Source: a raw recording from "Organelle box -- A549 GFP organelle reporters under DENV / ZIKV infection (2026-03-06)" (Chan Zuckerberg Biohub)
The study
Live human lung adenocarcinoma A549 cells, with one GFP-tagged organelle marker per well, were imaged in 3D every 6 h on a spinning-disk confocal in two uninfected wells, a Dengue-virus well and a Zika-virus well. With this marker there are 17 uninfected fields (wells A4, B4), 9 Dengue and 8 Zika.

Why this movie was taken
It is one uninfected control field, well B4, from a systematic collection comparing organelles with and without infection; it was not chosen for what it shows. Left panel: GFP-tagged ATG101, a marker for autophagosome formation sites, as a maximum projection that may not span the cells' whole depth, reduced in size, gamma 0.7, fixed contrast; the brightest parts can saturate. Right panel: label-free phase of the same field, one plane, reconstructed from brightfield. No virus was added to this well. Scale 0.353 µm per pixel. Only 4 frames, at 0, 6, 12 and 18 h after the first frame, so cells can move, divide or detach unseen between frames. No correction for bleaching, drift or focus was added. Fields of one well may overlap and are not independent replicates.

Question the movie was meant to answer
In uninfected cells, how is the ATG101 signal distributed, and do it, cell shape or cell number change over 18 h, as a baseline for the infected wells?

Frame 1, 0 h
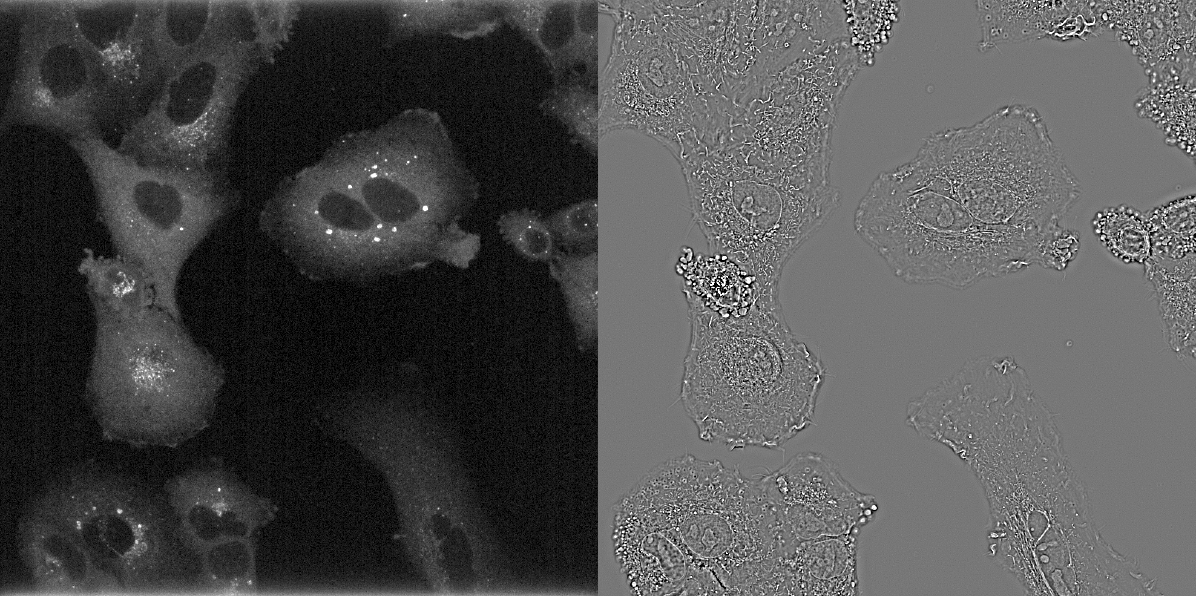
These A549 lung carcinoma cells carry GFP-tagged ATG101, a subunit that stabilises ATG13 within the ULK1 complex, the kinase assembly that starts autophagy. In other work, most of this complex stays dispersed in the cytosol while nutrients keep mTORC1 active. Starvation or damage gathers it into short-lived puncta on the ER, where autophagosomes form. This uninfected field shows how much the marker and the cells vary without virus.

At 0 h most ATG101 is in the soluble pool: cytoplasm glows diffusely and nuclei are dark, so little tagged protein enters them. Its punctate pool differs between neighbours. Several cells hold dozens of fine puncta clustered beside or over the nucleus, one cell has almost none, and a large, apparently binucleate cell carries about ten much bigger, brighter bodies around its nuclei. The fine clusters could be basal initiation sites, but their tight juxtanuclear grouping would also fit endosomal or lysosomal membranes. The large bodies look too big for typical initiation sites and are perhaps aggregates or protein retained on lysosomes; one marker cannot distinguish these.

Most cells are well spread and adherent, in a sparse layer with open substrate to move into. A few are compact and granular, including one wedged between two spread cells, and may be poorly attached, stressed or dying.

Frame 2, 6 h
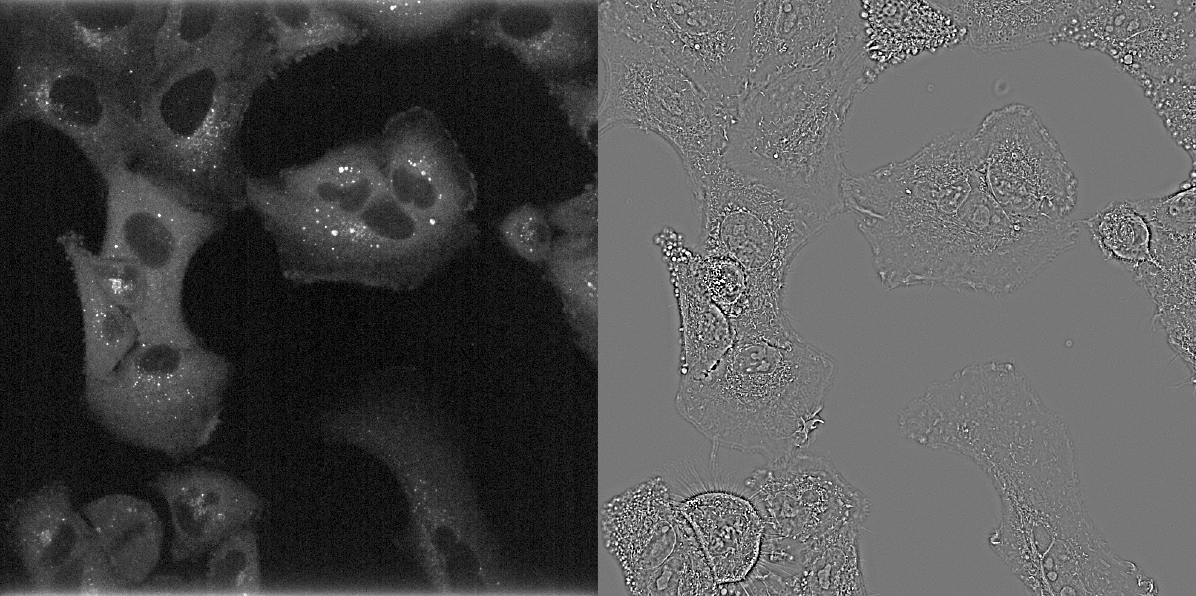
Over these 6 h the control layer is proliferating, and ATG101 puncta are rearranged while the soluble pool persists. In the lower-left group, one cell has entered mitosis: it has rounded on radiating retraction fibres, its dark nucleus is gone, and a dark bar, probably the metaphase plate seen edge-on, crosses cytoplasm that ATG101 now fills. The coarse perinuclear puncta of the cell that lay there at 0 h are reduced to a few faint specks. In other work, CDK1 represses autophagy initiation during mitosis (PMC7138195), which would fit, though one cell is weak evidence.

The cell that held a dense punctate cluster now sits beside an extra cell. Both have small nuclei and scattered puncta, as expected if it divided and shared its vesicles, although the neighbour could have migrated in or spread out from the compact clump, whose beaded edge it now carries. The two-nucleus cell has given way to three nuclei, two of them small and lobed on either side of a smooth oval one, with large bodies around all. Perhaps two closely overlapping cells were present and one divided; division of a binucleate cell is also possible.

Beside one upper nucleus, ATG101 outlines ring-like structures, favouring vesicle membranes, though early autophagosome membranes can also form rings. The wedged compact cell keeps its tight cluster and has not detached.

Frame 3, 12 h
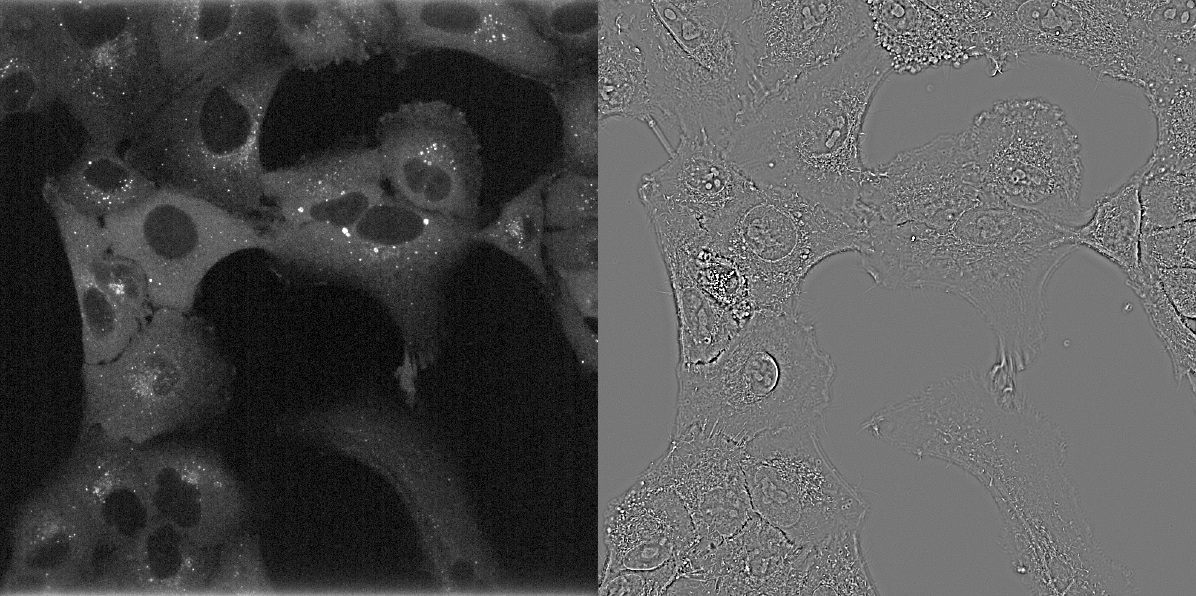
Cells in this control layer keep spreading and joining up, covering about half the field against 43% at 6 h, while ATG101 stays mostly soluble. In the lower-left group, the mitotic cell has been replaced by flattened cells with dark nuclei and juxtanuclear puncta. Re-formed nuclear envelopes would again exclude ATG101, and punctate sites are back, although the division itself and the daughters' identities were missed. The nearly puncta-free cell has a larger nucleus, about 280 µm² against 200 µm² at 0 h, as expected of a cell growing through interphase.

The central group, now three nuclei with the right-hand cell clearly bounded, broadly contacts the left group. It also sends a fibrous process down to the elongated cell, while the small compact cell on its right has spread and reaches it with a narrow extension. That neighbour was therefore viable; it kept a dark nucleus while compact, so it was not in mitosis when imaged and was more likely still spreading.

Large ATG101 bodies persist in the central group, and a fine cluster still hugs the upper nucleus. In other work, ATG13 stays at a forming autophagosome for only about 3 min (PMC7138195), so these sites are either long-lived deposits or membranes, or continually renewed. The lowest cell of the left group has exchanged scattered puncta for a finer juxtanuclear cluster. The wedged cell keeps its cluster and is as granular as before, with no clear sign of decline.

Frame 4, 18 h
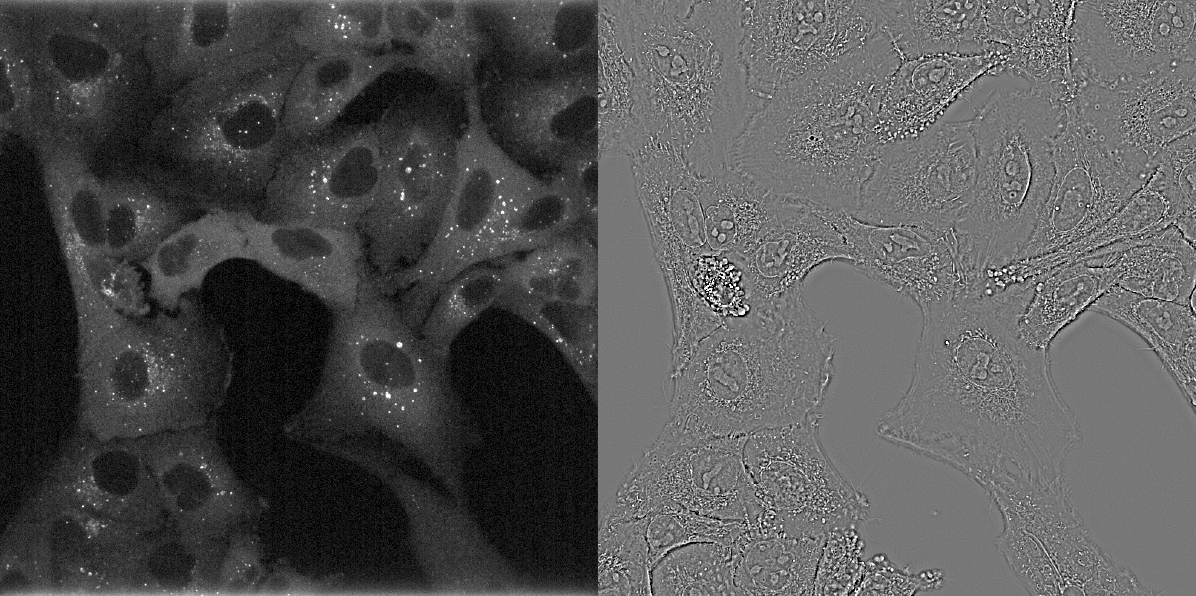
The control layer is still closing its gaps, with cells over about 64% of the field, and most ATG101 stays cytosolic. The smooth, nearly puncta-free cell of the left group has given way to two similar cells joined in an arch. Their nuclei, about 120 and 150 µm², together match the 280 µm² of the single nucleus before, so it probably divided and its daughters kept its low-puncta state.

Large ATG101 bodies now lie in three adjacent cells, each apparently with one nucleus; the lowest has moved down against the elongated cell. The central group has therefore separated into mononucleate cells, as expected if the earlier nuclei belonged to overlapping cells. The bodies persist in this group at about 2 µm, favouring stable deposits or retained membranes over brief initiation sites.

Cells with many bright puncta have filled space to the right. One still trails a thin process to the upper cells, so it probably migrated down from there. Their arrival contributes to a rise in bright puncta per cell area, which also occurs, more weakly, elsewhere in the layer. The wedged cell keeps its ATG101 cluster and has a ragged edge where neighbours have drawn away. It is perhaps somewhat smaller but no more granular than at 0 h, so it may be stressed or dying, but its fate is not shown.

Across 18 h, neighbours range from a few puncta to dozens while the field average changes less than twofold, so infected wells need comparison cell by cell.

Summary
ATG101 stabilises ATG13 in the ULK1 complex, which starts autophagy (PMC3330011). In other work, the complex stays mostly cytosolic in fed cells and gathers briefly at autophagosome formation sites. These uninfected A549 cells fit that picture: at all four times most ATG101 is diffuse in the cytoplasm and excluded from nuclei, with a punctate pool that varies between neighbours. At 0 h, cells hold fine juxtanuclear clusters, few puncta, or coarse bodies, about ten of them in a two-nucleus cell or overlapping pair. At 6 h a lower-left cell is in mitosis, rounded on retraction fibres with a probable metaphase plate and few puncta; flattened cells with dark nuclei and puncta occupy its place at 12 h. Cells cover about 40% of the field at 0 h and 64% at 18 h. Between 12 and 18 h the low-puncta cell was replaced by two similar cells, probably daughters. The central group resolved into mononucleate cells that kept large bodies. One compact, granular, wedged cell stayed compact and kept its ATG101 cluster throughout; its fate is unclear.

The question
The movie answers it partly. All four frames show the baseline distribution clearly: mostly diffuse cytoplasmic ATG101, dark interphase nuclei, and puncta ranging from a few to dozens per cell, often near the nucleus. The typical cytoplasmic brightness is steady. Bright puncta per cell area are similar from 0 to 12 h, then rise about 1.6-fold by 18 h, partly because puncta-rich cells occupy the right side. There is no field-wide switch. Two other uninfected fields had similar or higher densities, so a rise of this size in an infected field would not by itself show a viral effect. Cell shape changes through mitotic rounding (6 h), spreading and bridging (12 h) and tighter packing (18 h). More cells are in view by 18 h, but division and migration across the field edge cannot be separated. Six-hour gaps, an incomplete projection, possible bleaching and fields that are not independent replicates prevent measurement of puncta turnover or autophagic flux.

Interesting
1. Large ATG101 bodies, about 2 µm across, recur in the central group from 0 to 18 h, and three neighbours hold them at the end. In other work ATG13 stays at an initiation site for about 3 min (PMC7138195). They could be aggregates or lysosome-retained protein passed on at division. Persistence in the group is fairly certain; identity and inheritance are not. Minute-scale tracking, photobleaching recovery, and LAMP1, p62 and LC3 co-labelling would test this.

2. The low-puncta state appears in both probable daughters at 18 h, whose two nuclei together match the area of the single nucleus at 12 h. It could reflect heritable low autophagy initiation or simply tag expression level. Confidence is moderate. Lineage tracking with endogenous ATG13 staining, an LC3 flux assay and mTORC1 inhibition would distinguish these.

3. The mitotic cell at 6 h has few puncta where a cell with coarse perinuclear puncta lay at 0 h, and the cells there have puncta again at 12 h. This fits the known repression of autophagy initiation in mitosis (PMC7138195), but puncta could also have dispersed or left the projected depth as the cell rounded. Confidence is low from one cell. Imaging every minute with a DNA dye and ATG13 or WIPI2, with and without CDK1 inhibition, would test it.

